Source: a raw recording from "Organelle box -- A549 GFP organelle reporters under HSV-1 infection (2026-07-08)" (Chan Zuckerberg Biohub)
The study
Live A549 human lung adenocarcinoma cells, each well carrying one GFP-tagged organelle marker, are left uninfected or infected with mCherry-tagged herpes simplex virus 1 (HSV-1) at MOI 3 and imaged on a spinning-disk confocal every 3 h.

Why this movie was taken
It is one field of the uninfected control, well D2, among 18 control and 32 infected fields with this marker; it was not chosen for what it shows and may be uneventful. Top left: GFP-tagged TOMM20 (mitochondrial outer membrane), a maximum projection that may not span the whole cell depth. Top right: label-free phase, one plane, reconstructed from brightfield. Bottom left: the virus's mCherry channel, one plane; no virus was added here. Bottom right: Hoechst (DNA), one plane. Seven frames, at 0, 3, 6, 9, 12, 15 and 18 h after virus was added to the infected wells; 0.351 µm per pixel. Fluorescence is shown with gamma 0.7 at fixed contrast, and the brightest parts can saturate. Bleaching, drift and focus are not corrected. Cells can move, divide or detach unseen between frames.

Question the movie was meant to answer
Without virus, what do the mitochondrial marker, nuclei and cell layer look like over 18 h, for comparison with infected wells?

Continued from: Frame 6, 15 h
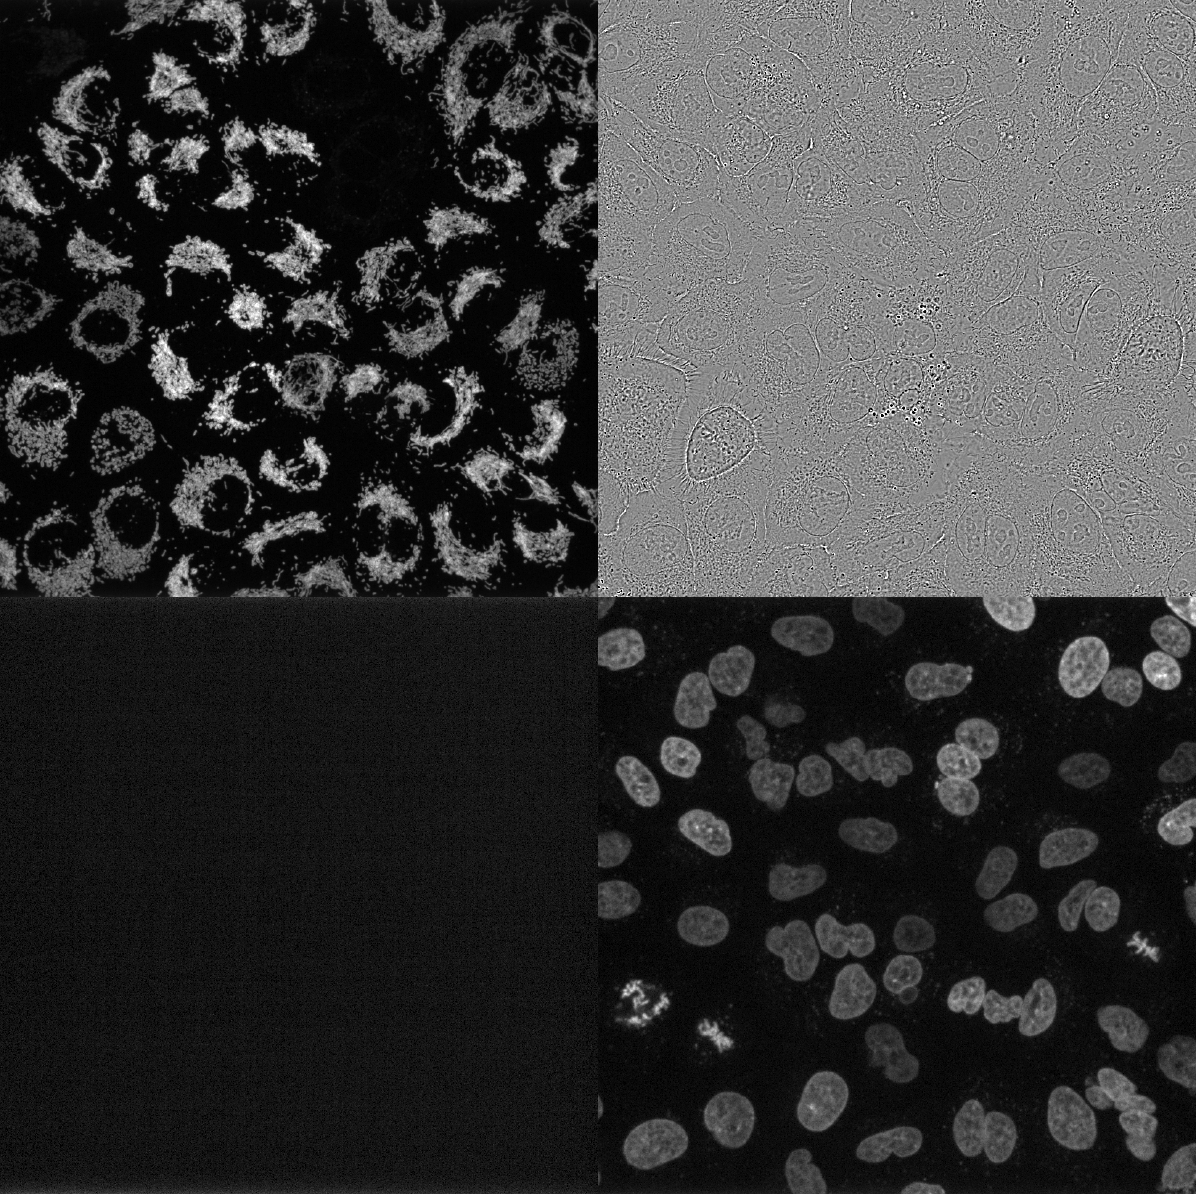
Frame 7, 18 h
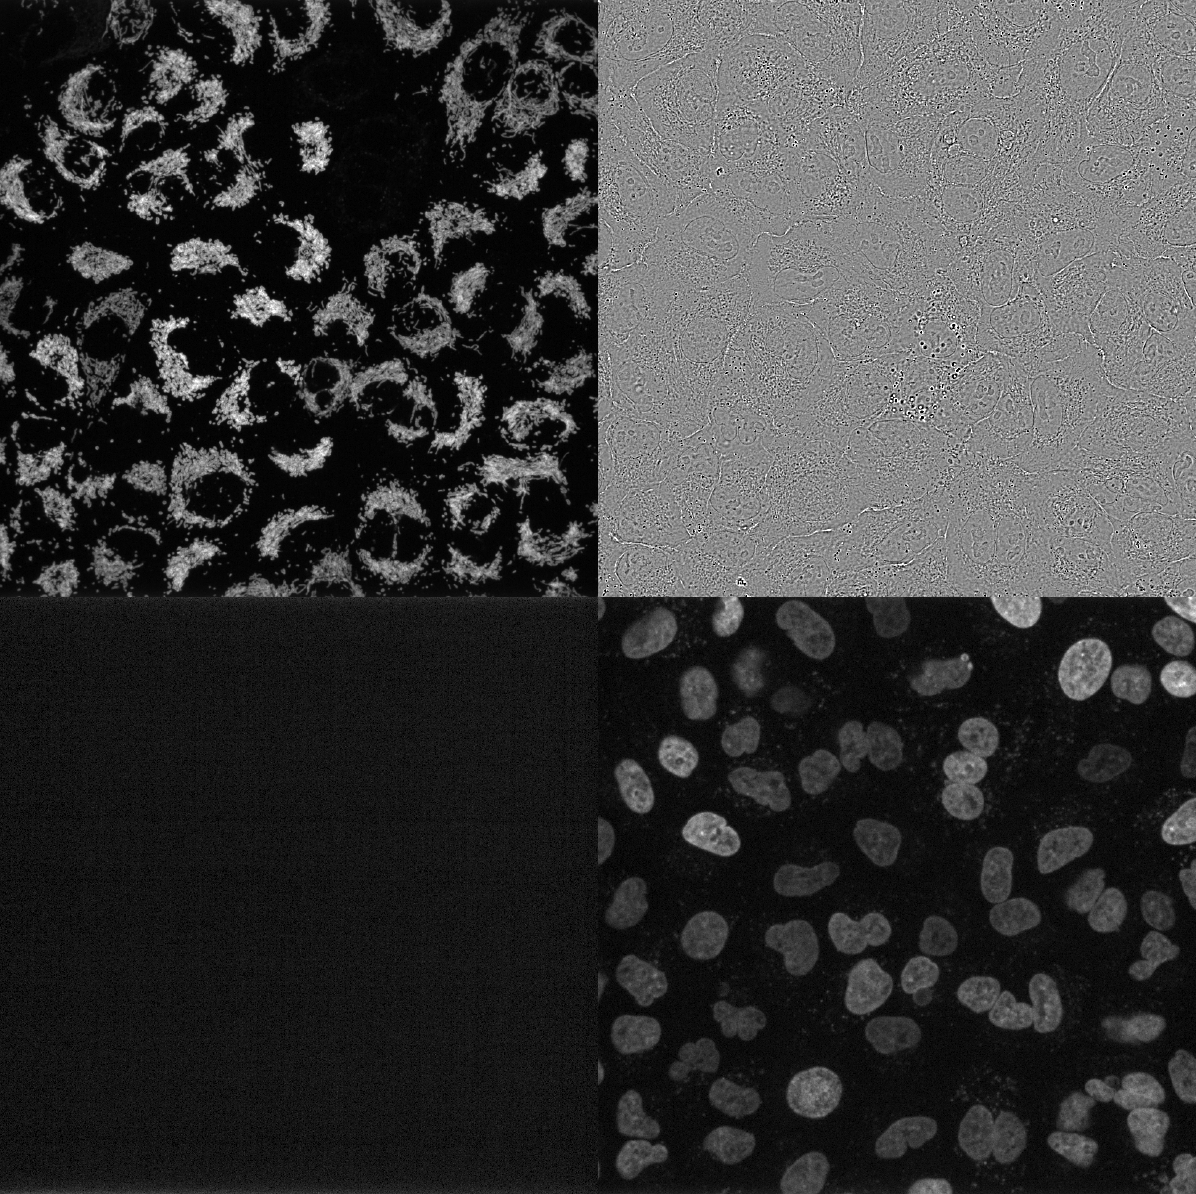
The uninfected sheet has finished another round of division. All three 15 h mitotic cells have exited: on the left, pairs of nuclei, several of them lobed, replace the condensed chromosomes of both neighbours, and a closely spaced pair replaces the right-hand plate. Two large interphase nuclei at lower left and one at lower right have also become pairs, so those cells divided unseen. The daughters hold separate, denser TOMM20 networks, again supporting reversible mitotic fragmentation. No mitotic chromosomes remain visible, though one rounded, coarsely granular nucleus at lower left of centre may be nearing prophase.

Next to the new daughters, an undivided cell's mitochondrial ring has opened into two caps, probably because crowding reshaped it. Below the former gap, two adjoining nuclei still share one mitochondrial ring, with a thin strand now clearer between them. They are the products of the lower-margin division seen at 9 h, when each had its own network, so cytokinesis probably failed or reversed; tightly pressed sisters remain possible without a membrane label.

The gap stays sealed. One cell beside it keeps bead-like mitochondria and the upper pair of nuclei stays lobed, so nuclear lobing, fragmentation and changing mitochondrial polarity all belong to the virus-free baseline. mCherry remains at background.

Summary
Uninfected A549 cells form an epithelial sheet that spreads into free space while dividing. At 0 h the sheet surrounded a large gap of about 5,000 square µm and a smaller one at the lower margin; the small gap closed by 9 h, and bordering cells narrowed the large one through 12 h and sealed it by 15 h, probably by lamellipodial crawling and crowding from new daughters. Separate nuclear outlines rose from about 34 to 54. Mitotic cells were caught at 6, 12 and 15 h, probably also at 0 h (a bridged anaphase), and many other divisions fell between frames.

TOMM20 outlined mitochondria held mostly as one-sided crescents, sometimes rings, and single cells switched between these within hours. In most of the mitotic cells at 6 and 15 h, mitochondria scattered as short rods, whereas the probable prometaphase cell at 15 h kept a denser network and the 0 h anaphase kept threads. By the next frame daughters held denser separate networks. In other cells, CDK1 and Drp1 drive this fission (PMC7998912) and fusion later reverses it. Left of the gap one pair of nuclei stayed lobed throughout while neighbouring lobed nuclei smoothed by 6 h, so lobing was lasting in some cells and transient in others.

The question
The movie answers clearly for this field, and only partly for uninfected wells generally. Without virus, most nuclei stay smooth, evenly stained ovals, but lobed, paired and touching nuclei are present from 0 to 18 h. Mitochondria mostly remain perinuclear crescents or rings; fragmentation accompanies mitosis (6, 15 h) but bead-like mitochondria also occur in some interphase cells from 0 h on. The layer stays attached, divides and closes its gaps (0, 9, 15 h). mCherry remains at background in every frame. Three other control fields, one from this well and two from another, likewise gain nuclei, largely fill their free space and stay free of mCherry. Rounding alone therefore cannot mark infection, since mitotic cells round too. Three-hour sampling, a possibly incomplete mitochondrial projection and single-plane Hoechst limit quantitative comparison, including of brightness.

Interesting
1. Isolated TOMM20 dots nearly doubled between 0 and 18 h, but nuclei rose by over half, and the isolated pieces showed no clear shortening. A true shift of interphase mitochondria toward fission is therefore unproven; dense networks cannot be resolved into single mitochondria here. Low confidence. Test: measure fragment length per cell at higher resolution, with less illumination or fresh medium, and with Drp1 inhibited.

2. Granule-rich cells, one with a small satellite nucleus, held part of the gap's left border within about 5 µm from 0 to 12 h, while the right border advanced by up to 20 µm between 9 and 12 h; the multilobed pair sat one row behind. Faulty earlier divisions may have left poorly motile, perhaps senescent cells. The stillness is clear, its cause uncertain. Test: track edge speed against DNA content, with p21 and lysosome markers.

3. Three nuclei in a TOMM20-poor patch above the gap's right side lay side by side at 0 h and stayed pressed together from 3 to 18 h without visible division. Two nuclei at the lower margin, born by a division before 9 h with separate networks, shared one mitochondrial ring by 15 h. These may be multinucleate cells after failed or reversed cytokinesis. Low confidence for the trio, moderate for the pair. Test: a membrane label and imaging every few minutes.

